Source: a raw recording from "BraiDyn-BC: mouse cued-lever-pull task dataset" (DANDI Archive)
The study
25 water-restricted, head-fixed mice were imaged over 15 sessions while learning to pull a lever with the right forelimb within 1 s of a tone and hold it for water. The collection was made to relate cortex-wide activity to movement and behavioural change; rest and anaesthetised sensory sessions were added.

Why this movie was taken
One of many recordings, not chosen for its content. Awake male VGluT1-Cre::Ai162 mouse VG1-GC#116, 122 days old, training day 15. GCaMP6s in excitatory neurons reports population calcium, not single cells, through intact skull. Olfactory bulbs top, visual cortex bottom, left hemisphere left. Left panel: blue-excited fluorescence. Right panel: blue minus violet dF/F against each pixel's 25th percentile in the clip, -4.2% (black) to +25.2% (white); brighter is more active, some vessel signal remains. Nine raw frames averaged per frame, about 0.3 s apart, 0-59.4 s; brief events are blurred. Scale not recorded. Tone with successful pull 3.8 s; water 4.1 s; licks 4.3-5.7, 9.6-10.2, 18.4, 32.4-32.7 s. Lever pulling recurs throughout, with longer bouts at 4.0-7.2, 9.6-11.8, 16.7-18.2, 31.9-33.6, 50.2-51.8 and 53.8-55.4 s. Load-sensor movement is highest in 10-12 and 32-34 s.

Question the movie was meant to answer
Does activity across the dorsal cortex change around the tone, pulls, licks and body movement, and if so where and when?

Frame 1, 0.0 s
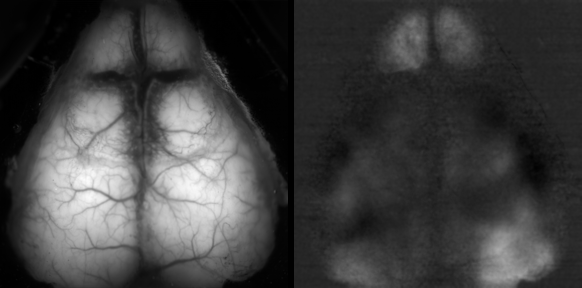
Excitatory neurons across the mouse's dorsal cortex and olfactory bulbs carry GCaMP6s, so local firing and synaptic drive appear as summed calcium seen through the skull. Motor areas lie anteriorly, somatosensory cortex more laterally, retrosplenial cortex along the posterior midline and visual cortex at the back. In other work, motor cortex sends commands to brainstem and spinal cord, sensory areas receive thalamic input about touch and limb position, and callosal fibres link the hemispheres. Because descending pathways cross, the right forelimb's pull should most directly engage left forelimb motor and sensory cortex, although licking and body movement usually recruit both sides. After 15 sessions the tone should predict water, so the test is whether tone, pull and reward evoke separable patterns.

Now, 3.8 s before the tone, activity is patchy rather than globally high. The right posterior visual region is strongly active and its left counterpart weaker, while both bulbs are moderately raised, probably through sniffing-related input to mitral and tufted cells. A faint focus marks right lateral, probably somatosensory, cortex; frontal motor areas and the midline stay near their low baseline. The visual asymmetry could reflect spontaneous or visual drive, though residual haemodynamic signal may contribute.

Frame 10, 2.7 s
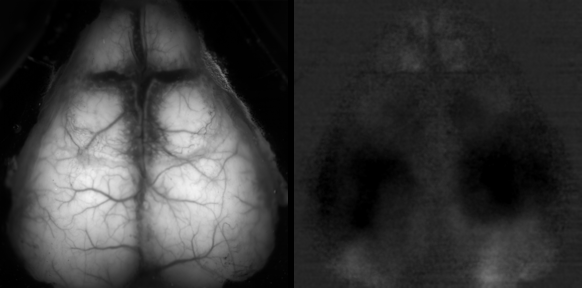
A brief lever pull at 0.1-0.7 s, before any tone, comes with a wave of excitation through the somatosensory cortex of both hemispheres, followed by a trough. By 0.6 s, excitatory populations are active in roughly mirror-image oblique bands, probably across limb and trunk areas; the bands sharpen through 1.2 s and largely fade by 1.8 s. In other work, moving a mouse's forelimb passively activates the opposite forelimb sensory cortex and primary motor cortex [PMC10097678], so touch and limb-position feedback from the right forelimb could drive the left band. The equally strong right band calls for more: posture, the other limbs, or shared thalamic and callosal drive.

By 2.4-2.7 s, somatosensory and neighbouring parietal cortex on both sides lies well below baseline, more broadly on the right. Withdrawn feedback or local inhibition could explain this, but dilating vessels 1-2 s after activity also absorb light, so imperfect haemodynamic correction may deepen it.

The midline sinus flashes at 0.3 s with the pull and has faded by 0.9 s, probably through venous or brain movement during effort. The bulbs rise through 0.6-1.2 s, just after the pull, then subside, consistent with a sniffing bout. The right visual burst fades within about 1 s, with modest activity returning in both posterior visual regions by 2.7 s. Frontal motor cortex shows no strong preparatory rise.

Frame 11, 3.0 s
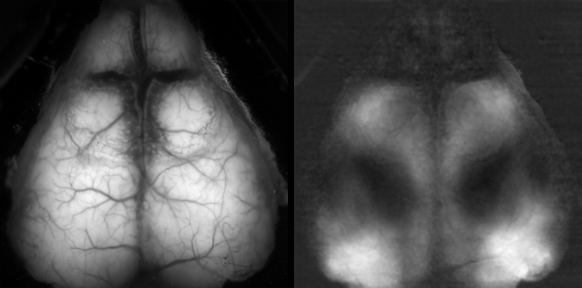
About 0.8 s before the tone, excitatory neurons in posterior visual and frontal motor cortex become active together on both sides. Between 2.7 and 3.0 s, the weak visual activity grows into strong, nearly symmetric domains, while anterolateral, probably secondary motor, cortex rises from near baseline. Weaker activity follows the medial motor strip into midline retrosplenial cortex. The rise is too fast for blood flow to be its main cause; faint outlines at the skull edge hint at a small head or brain shift, which would not create such broad domains.

The tone cannot have triggered this, and its bilateral spread argues against a right-forelimb command alone. An arousal change, the build-up to a self-initiated movement or unrecorded visual input, shared through thalamic and callosal pathways, could explain it; anticipation is possible but untested.

Somatosensory-parietal cortex remains the least active cortical zone, although its trough has narrowed and lifted slightly. The bulbs, near baseline since about 2.1 s, stay there as cortex activates, so this is not a uniform brightness change.

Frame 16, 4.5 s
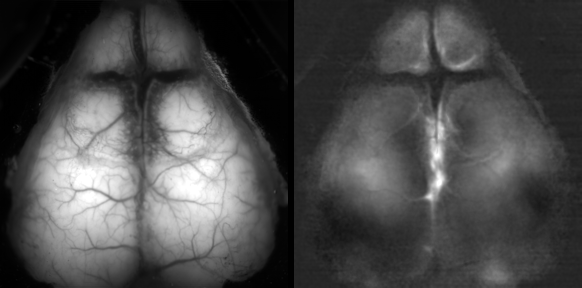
The tone, pull and water coincide with a switch from the earlier visual-frontal pattern to bilateral somatosensory excitation. The visual and frontal bursts decay by 3.6 s, with retrosplenial cortex briefly outlasting them. Because this happens before the 3.8 s tone, it weakens the idea of sustained anticipation.

As the pull starts, somatosensory cortex climbs out of its trough, faintly at 4.2 s and clearly by 4.5 s. The left, probably limb, area is stronger and broader, as expected from touch and proprioception of the right forelimb plus motor-cortex input. The weaker right focus and modest frontal rise may reflect licking, posture or callosal drive; pull, water and first licks are too close to separate. Posterolateral cortex stays low, except for a small right visual patch.

The brightest change, along the midline from 3.9 s, follows the sagittal sinus and its branches, so it probably reports blood volume or brain movement during effort. The bulbs rise too, perhaps through sniffing, but their bright rims share this vascular signal.

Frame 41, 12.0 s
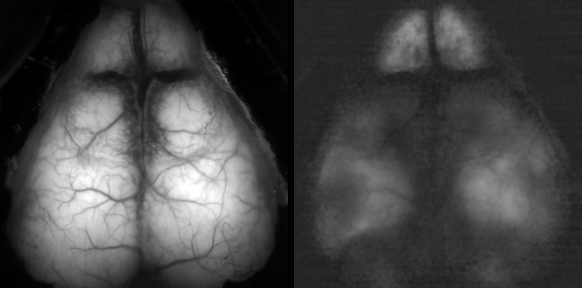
Two pulling bouts each engage somatosensory cortex on both sides, with a quiet gap between them. During the rewarded bout, excitatory populations in probable limb and trunk areas form strong paired domains at 5.7 s that spread anterolaterally by 6.9 s. By 8.4 s, after pulling stops, only faint oblique bands remain. The second bout starts with bilateral visual activity, already present just before it at 9.3 s, and weak somatosensory signal at 9.6 s, then rebuilds the somatosensory-anterolateral pattern by 10.8 s. Licks are listed but no tone or water, so reward is not required; limb feedback, posture and the peak in body movement are likelier drivers.

During the second bout the probable forelimb area stays stronger on the left, averaging about 12% against 8%, as expected if right-forelimb feedback contributes. Only after pulling ends, at 12.0 s, is the right side stronger, mainly in the more medial, probably hindlimb or trunk, area, so other body movement must also feed in. Frontal activity has by then receded while somatosensory-parietal activity persists, perhaps through residual movement or slow calcium decay.

The sinus signal returns at 9.6 s and fades as cortex brightens, supporting a vascular or brain-movement origin tied to bout onset. The bulbs peak at 7.5 s, just after the first bout, and stay bright at 8.4 s without vascular rims, so they probably follow breathing or sniffing.

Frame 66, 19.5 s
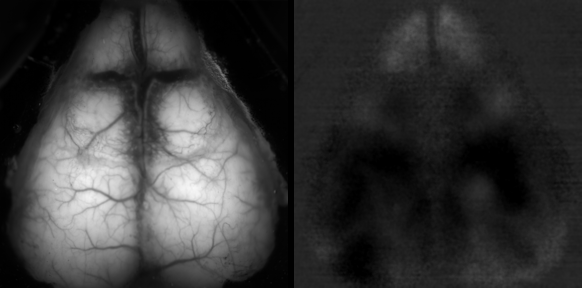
Somatosensory cortex completes two more cycles of shared excitation, one with a brief pull and one with a long bout, then drops into a deep bilateral trough. The earlier bout's response largely collapses by 13.2 s, leaving lateral foci. Both visual areas then rise to about 8% at 13.5 s, some 0.9 s before a brief pull at 14.4-14.6 s. The limb areas lift out of a shallow trough with that pull, peak at 14.7-15.0 s at only about 3%, and leave a narrowing right oblique band at 15.6 s. No visual burst precedes the long bout that starts at 16.7 s, although midline retrosplenial cortex is active at 16.5 s. Broader limb bands appear at 17.1 s and strong limb and lateral domains by 18.0-18.3 s, with right posterior visual cortex also active.

By 19.5 s, after pulling stops, these territories lie far below baseline apart from a right medial focus. Reduced limb feedback, local inhibition and imperfectly corrected vasodilation could combine; the stronger 12.0 s response left a shallower trough at 13.8-14.1 s, so blood-flow carryover in proportion to activity fits poorly.

The sinus signal flashes at 14.4 s with the brief pull and again during the long bout, so even a small effort suffices. The bulbs peak at 15.0 and 18.3 s, each just after pulling, and then dim, perhaps with sniffing.

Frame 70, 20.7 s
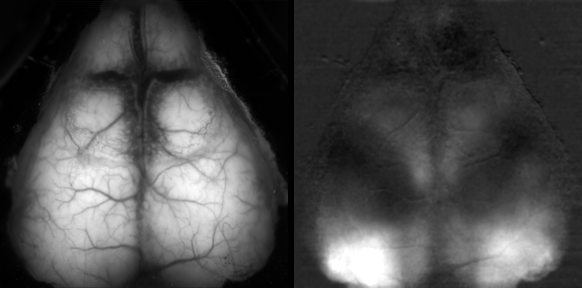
Posterior visual cortex fires a strong bilateral burst about 2.5 s after the long pulling bout ends, with no tone, water or lick listed. Anterolateral frontal, probably secondary motor, populations rise first, forming paired foci at 19.8 s that become diffuse by 20.1 s. Visual cortex stirs on the right at 20.1 s and on the left by 20.4 s, then surges on both sides by 20.7 s, most strongly on the left. A medial strip, probably medial motor to anterior retrosplenial cortex, brightens with it, also more on the left.

Somatosensory-parietal cortex recovers from its trough but remains low, and the bulbs dim. This resembles the 3.0 s pattern, so visual-medial recruitment is a recurring state that needs no upcoming tone. Arousal, a brief movement or unrecorded visual input could trigger it through thalamic and callosal pathways. Sharp vessel outlines suggest a slight brain shift, as at 3.0 s, but cannot explain such broad domains.

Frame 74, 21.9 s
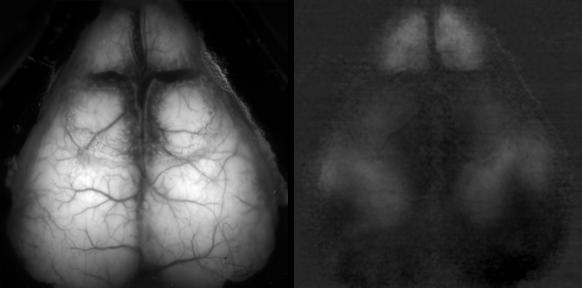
The cortex passes from its visual burst through frontal activity to somatosensory excitation within about 1.2 s, and the somatosensory phase comes with a brief lever pull at 21.3-21.9 s. As posterior visual activity falls at 21.0 s, anterolateral, probably secondary motor, populations strengthen on both sides to about 8%. They persist more weakly at 21.3 s as the pull starts and largely fade by 21.6 s, when paired oblique bands emerge in probable limb and trunk somatosensory cortex. These bands are clearer at 21.9 s. Limb feedback from the pull is the simplest reason for the somatosensory phase to come last; the visual and frontal phases precede the pull and could belong to its preparation or to a rise in arousal, but frames alone cannot show signal transfer between areas.

A similar switch at 3.0-4.5 s also ended in a pull, with a tone and water. Here neither cue nor reward is listed, so the pull is the shared element.

Visual cortex ends below baseline, deeper on the right although the left burst was stronger, so blood-flow carryover proportional to activity does not fully explain it. The sinus signal lasts through 21.3-21.6 s, with the pull, and vanishes within 0.3 s, favouring brain movement or venous pressure over slow dilation. The bulbs brighten from 21.6 s, together with the limb areas and without vascular rims, probably with sniffing.

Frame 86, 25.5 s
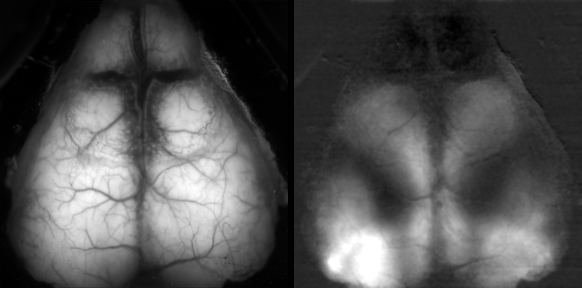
The cortex runs through two visual cycles on either side of a momentary lever pull at 23.6 s. Somatosensory excitation collapses by 22.5 s as both posterior visual areas rise. They burst to about 16% at 22.8 s, some 0.8 s before the pull, and retrosplenial cortex joins by 23.1 s while frontal cortex stays quiet. So the visual-frontal pattern I described is not a fixed unit.

With the pull, only a faint, left-biased limb-area focus appears at 23.7 s, as a very short right-forelimb movement might give; then most of cortex falls low. At 24.3 s only small paired frontal motor and lateral, probably whisker somatosensory, populations stand out. By 24.9 s the lateral foci and the medial motor-retrosplenial strips brighten while visual cortex is deeply suppressed, and frontal cortex reaches about 10% at 25.2 s. Visual cortex then surges by 25.5 s, strongest on the left, so here frontal activity clearly leads. The foci at 24.3 s lie nearer the midline than those at 19.8 s, so they need not be the same area. Whisking, arousal or a small movement could precede the visual recruitment. This reversal within 0.6 s is too fast for blood flow alone.

Limb-trunk cortex stays low, and the bulbs, bright at 22.5 s, are dim throughout the surge.

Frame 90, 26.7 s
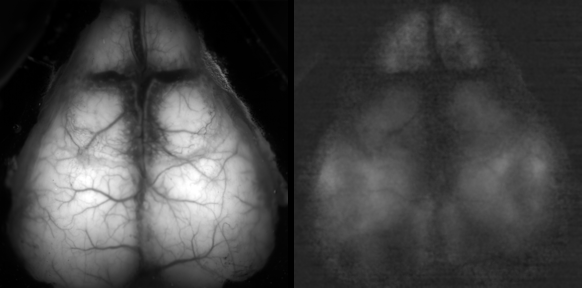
The cortex again hands excitation from visual to frontal to somatosensory areas within about 1 s, and the somatosensory phase coincides with a brief lever pull at 26.0-26.6 s. As the left-biased visual burst weakens at 25.8 s, frontal motor and retrosplenial populations peak on both sides, near 16-18%, with limb cortex already rising. By 26.1 s, as the pull starts, frontal activity is diffuse, retrosplenial cortex lingers and limb-trunk areas reach about 10%, close to their peak. Lateral, probably whisker or face, foci stand out at 26.4 s against this broad, nearly symmetric activity, which weakens by 26.7 s as the pull ends.

This repeats the order seen around 3.0-4.5 and 20.7-21.9 s, and each time the sequence ends in a pull. The late somatosensory phase therefore fits touch and limb feedback, while the visual and frontal phases come before the lever moves and are probably linked to preparing the movement or to arousal. The near symmetry suggests that posture or whisking contributes too.

The sinus signal peaks at 26.1 s, at pull onset, and is gone by 26.7 s. A changing skull-edge outline favours slight brain movement with the same action. The bulbs rise last, after this vascular signal clears, consistent with renewed sniffing.

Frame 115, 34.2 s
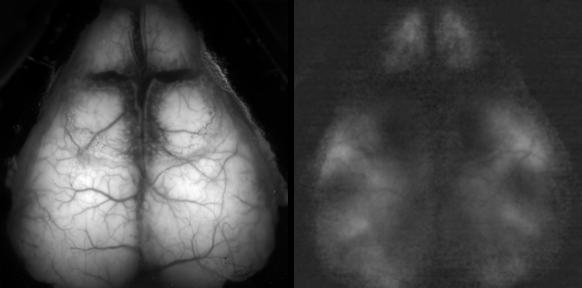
The cortex completes another visual-to-somatosensory cycle around a brief pull at 28.5-29.1 s, then enters the long pulling bout with widespread excitation. At 27.9 s, 0.6 s before the brief pull, both visual areas fire strongly with faint medial motor strips, while lateral frontal-somatosensory cortex is deeply suppressed. Frontal cortex follows at 28.5 s, and by 29.1 s this has reversed into paired limb-trunk bands, as in the earlier cycles that ended in a pull. These fade by 30.6 s, leaving mainly a right lateral focus, perhaps whisker, auditory or higher visual cortex.

At 31.8 s, just before the bout, retrosplenial cortex is active with little visual or frontal drive, so these areas can separate and a visual burst is not needed for a pull. By 33.0 s, after licking and during strong body movement, somatosensory and frontal cortex are broadly raised, with a left limb bias like that at 4.5 s, consistent with right-forelimb feedback. By 34.2 s, after pulling stops, limb activity weakens while anterolateral, probably orofacial, areas stay active on both sides, perhaps through continued mouth or face movement.

The sinus signal peaks at 32.4 s, soon after the bout begins, and persists at 33.0 s, probably reflecting effort-related vascular or brain movement. The bulbs again dim during the visual burst, recover with somatosensory activity, and peak near 33.6 s as pulling ends.

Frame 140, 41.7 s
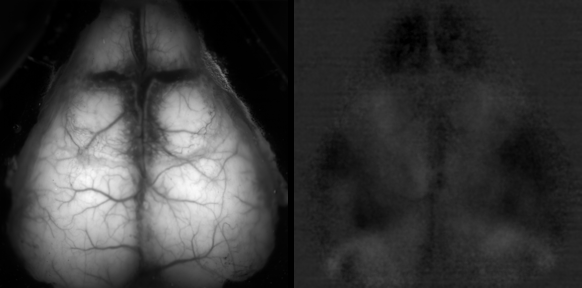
Limb-trunk somatosensory cortex is engaged by two further short pulls, then the cortex produces a visual burst without a limb response. Limb activity dips with the end of the long bout and rises again with a pull at 34.7-35.8 s; by 35.4 s anterolateral activity has given way to strong paired limb-trunk domains, which surround a less active lateral, perhaps whisker, zone. At 36.6 s, after that pull, the right medial domain clearly exceeds the left. Feedback from left limb or trunk adjustments could explain this; lingering right-forelimb drive fits poorly. The pattern collapses by 37.8 s, leaving faint medial motor and retrosplenial strips plus right posterolateral activity. Paired frontal motor foci then appear alone at 38.1 s, about 0.7 s before a pull at 38.8-39.7 s, with which weaker, nearly symmetric limb activity returns at 39.3 s.

At 41.1 s both visual areas burst to about 19% together with frontal and medial motor cortex, with no tone, water, lick or pull listed at that moment. By 41.7 s this has faded to weak visual and medial activity while lateral somatosensory-parietal cortex is suppressed on both sides.

The bulbs fall from about 9% to below -4% between 36.0 and 36.6 s, after the pull, while somatosensory activity is still strong, so they do not simply follow limb cortex. The right bulb outshines the left at 35.4 s, perhaps through unequal nasal airflow, although vascular signal could contribute.

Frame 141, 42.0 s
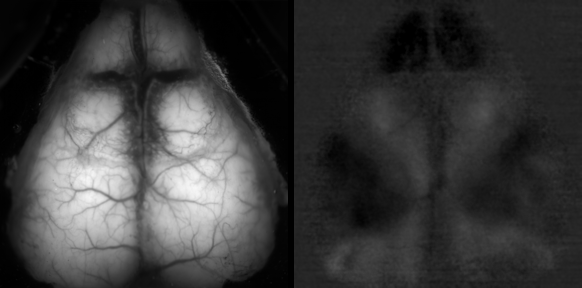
Paired frontal motor populations, probably secondary motor cortex, regain a little activity after the burst at 41.1 s, and both medial motor-retrosplenial strips strengthen, while limb-trunk and parietal cortex stays withdrawn. The frontal foci were barely visible at 41.7 s and rise from about 2% to 4% by 42.0 s, nearly symmetrically, with no tone, water, lick or pull listed. The step is small beside the 7% frontal response at 41.1 s, so it may be a flicker of the same active state as much as the start of a new event. Foci also preceded visual bursts at 19.8 and 24.3 s, although not in quite the same place each time. Visual cortex changes little: its weak activity spreads medially on the right and rises slightly at the left lateral edge.

The trough changes shape. It extends medially on both sides, while right lateral, perhaps whisker, cortex recovers slightly. This uneven change within 0.3 s suggests shifting excitation and local inhibition more than slow blood flow alone. The bulbs fall further, perhaps as sniffing pauses. Shared arousal, whisking or a small movement could drive the frontal rise.

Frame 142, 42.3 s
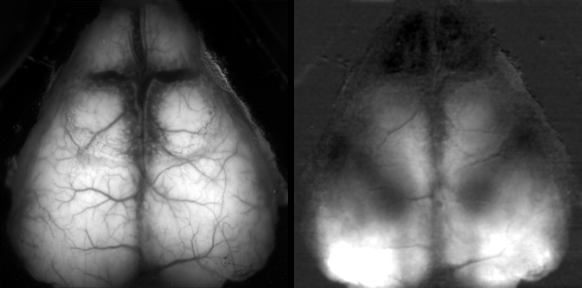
Posterior visual cortex fires a second strong bilateral burst, 1.2 s after the one at 41.1 s. Excitatory populations go from weak activity to the top of the display range on both sides, and most of the left visual area is clipped, which hides the true peak and the size of any hemispheric bias. The medial motor-retrosplenial strips brighten too, to about 14%, slightly more on the left, while the small frontal foci of the frame before spread into diffuse activity.

Excitation also reaches posterolateral and parietal cortex, shrinking the trough to paired medial islands, probably trunk or parietal areas, plus anterolateral foci, perhaps face or whisker cortex. These remain relatively low, and the bulbs stay dim, so the rise is selective.

No tone, water, lick or pull is listed at this moment. Several earlier bursts, such as 20.7, 25.5 and 27.9 s, came within about a second before a pull, so this may be another pre-movement or arousal state, probably shared through thalamic and callosal pathways. Frontal activity led by only a few per cent here and peaked with or after the visual burst in most earlier cycles, so a frontal trigger is not secure. Sharper vessel and skull-edge outlines suggest slight brain movement, which could accompany it but not create such broad domains.

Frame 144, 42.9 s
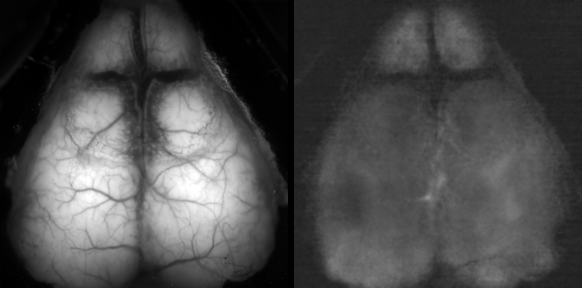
A brief lever pull begins at 42.6 s, and the cortex leaves its visual burst within 0.6 s for a nearly even, modest level of excitation. Posterior visual activity drops steeply by 42.6 s, while frontal cortex stays diffusely raised; by 42.9 s both are weak and the low medial islands, probably trunk or parietal cortex, have filled in. Limb cortex rises on both sides to about 5-8%, most visibly as a faint oblique band on the right, while a left lateral patch, perhaps whisker cortex, stays low. So the visual-to-somatosensory handover again accompanies a pull, but it is less distinct than at 26.7 s. The right bias is not what right-forelimb feedback alone predicts, and suggests that posture or other limbs take part.

Veins near the midline switch from darker than cortex at 42.3 s to brighter at 42.6 s, as the pull starts, then fade without clearing. GCaMP6s usually decays over several hundred milliseconds, so blood-volume change or brain movement may exaggerate this fall, and perhaps the burst's amplitude.

The bulbs recover strongly by 42.9 s, probably with renewed sniffing. Because venous signal persists, my earlier observation that they rise after it clears does not generalise.

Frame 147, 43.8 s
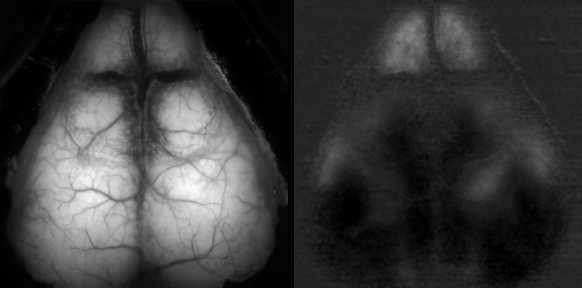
Somatosensory cortex is active through the last part of the brief pull, which ends at 43.4 s, and then most of the dorsal cortex falls into a trough. At 43.2 s excitatory populations form oblique bands, probably in limb-trunk cortex, on both sides, stronger on the right. The bands narrow by 43.5 s, and by 43.8 s the left has nearly gone while a compact right focus persists. Left limb or trunk feedback could sustain it. Anterolateral, probably face or whisker-related, populations also stay active on both sides, perhaps through continuing whisking.

Visual, medial motor and retrosplenial cortex sink below baseline. Blood volume rising 1-2 s after the burst may deepen this, but the left lateral patch was already low at 42.9 s and is now among the deepest, so local inhibition or withdrawn input probably contributes too. That patch lies close to the area activated by right-whisker stimulation in this mouse under anaesthesia, so whisker cortex is a reasonable reading. The bulbs stay bright, perhaps with sniffing, as the midline venous signal fades, ruling out a uniform brightness drop.

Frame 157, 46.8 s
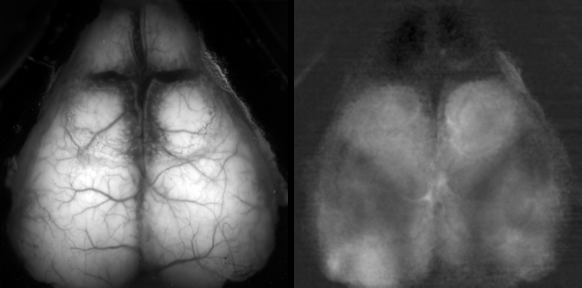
The cortex goes through two small pulling cycles with no tone, water or lick: one around a pull at 45.0-45.6 s, the other reaching a momentary pull at 46.9 s. A left-biased visual focus at 44.1-44.4 s gives way by 44.7 s to paired frontal motor and lateral, probably whisker, populations, then by 45.3 s, during the first pull, to limb-trunk bands and a right posterolateral focus. Limb-trunk activity is the last to fade, more slowly on the left, as frontal and visual cortex sink at 45.9 s; by 46.2 s most of posterior cortex is deeply low.

Visual cortex then bursts at 46.5 s, to about 21% on the left and 9% on the right, while limb-parietal cortex is suppressed. By 46.8 s motor cortex is broadly active on both sides with medial motor-retrosplenial strips, and left-biased visual activity is already waning. So the order is again visual before frontal, just before or as the lever moves. Limb-parietal cortex rises less, while the bulbs are below baseline, so the change is selective. Preparation for the pull or a shared arousal shift may drive it. Bright sinus and skull-edge signals suggest brain movement or vascular change that could inflate the amplitude.

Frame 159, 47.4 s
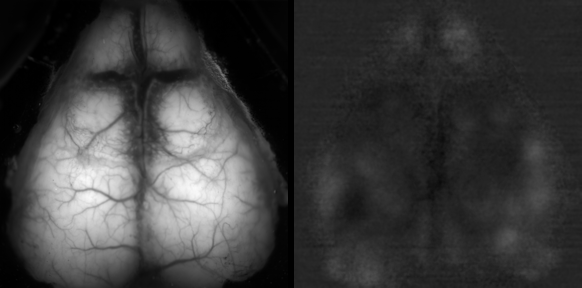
The cortex abandons its frontal activation within 0.6 s and falls to or just below baseline, after a somatosensory phase that is weak and short, as the momentary pull at 46.9 s might produce. At 47.1 s excitatory populations are modestly and almost evenly active: limb areas sit near 4-5%, with frontal and retrosplenial traces remaining. By 47.4 s motor cortex and the midline are low. Only lateral, probably whisker or face, populations on both sides, a compact right posterolateral focus and weak left-biased visual activity persist, with a faint left oblique band perhaps left from the limb response.

GCaMP6s usually clears more slowly than this near-complete loss. Veins near the midline also flip from brighter than cortex to darker by 47.1 s, so brain movement or blood-volume change with the pull probably inflated the 46.8 s peak. The left lateral patch, however, becomes the deepest trough while its neighbours stay active, suggesting local inhibition or withdrawn input.

The bulbs rise from below baseline, slightly more on the right, as cortex falls, probably as sniffing resumes; a uniform signal loss cannot explain this.

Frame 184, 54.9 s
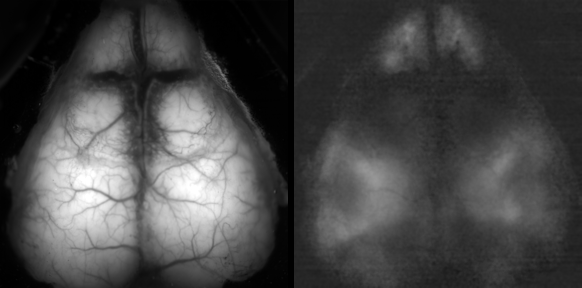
Excitatory populations in limb-trunk somatosensory cortex are recruited on both sides during two successive pulling bouts, but the lead-up differs. Before the first, both visual areas fire strongly at 48.6-48.9 s with medial motor strips. Frontal motor activity then climbs, reaching about 9-12% from 49.5 s to the bout's start at 50.2 s, while limb-parietal cortex stays near baseline. This could be preparation, since similar visual and frontal states have repeatedly come shortly before a pull. During pulling at 51.0 s the pattern has reversed into strong limb-trunk bands. These give way to a trough by 52.5 s, sparing right posterolateral-visual cortex.

Before the second bout there is only a small frontal rise with right visual activity near 52.8 s, and by 53.7 s both are quiet, so a strong visual-frontal burst is not an obligatory prelude. By 54.9 s limb-trunk activity again surrounds less active lateral, perhaps whisker, zones. Its left bias fits right-forelimb feedback; the near symmetry at 51.0 s suggests posture contributes.

The bulbs, deeply low before each bout, rise within both, perhaps with sniffing. The sinus signal at 50.1-51.0 and 53.7-54.6 s starts with each pull and probably reflects brain movement or vascular change.

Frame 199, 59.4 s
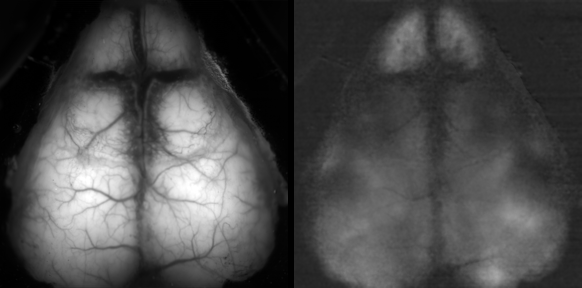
Limb-trunk somatosensory cortex disengages after the last long pulling bout, visual cortex takes over, and two small pulls follow with no tone, water or lick. The paired bands narrow by 55.8 s, still stronger on the left, as expected if right-forelimb feedback wanes, and nearly vanish by 56.7 s. Visual activity climbs on both sides from 56.4 s to about 10% at 57.0 s, joined by frontal motor cortex at 57.3 s, while medial parietal cortex is suppressed. A momentary pull comes at 57.7 s and limb areas rise to about 6-7% by 57.9 s as excitation evens out. Visual cortex does not switch off this time: it stays near 10%, extends into right posterolateral cortex at 58.5-58.8 s, and by 59.4 s, after a pull at 58.9-59.3 s, it remains raised beside renewed limb-trunk activity.

The bulbs stay far below baseline from 56.1 to 57.6 s and recover strongly by 59.4 s, probably as sniffing pauses and resumes. The sinus brightens with both pulls and midline veins turn dark at the end, so vascular change or brain movement may contribute.

Across the minute, limb-trunk activity accompanies long and brief pulls alike, and strong visual bursts tend to come shortly before a pull rather than at random. With one rewarded trial, tone and reward remain inseparable from pulling, although most pulls had neither.

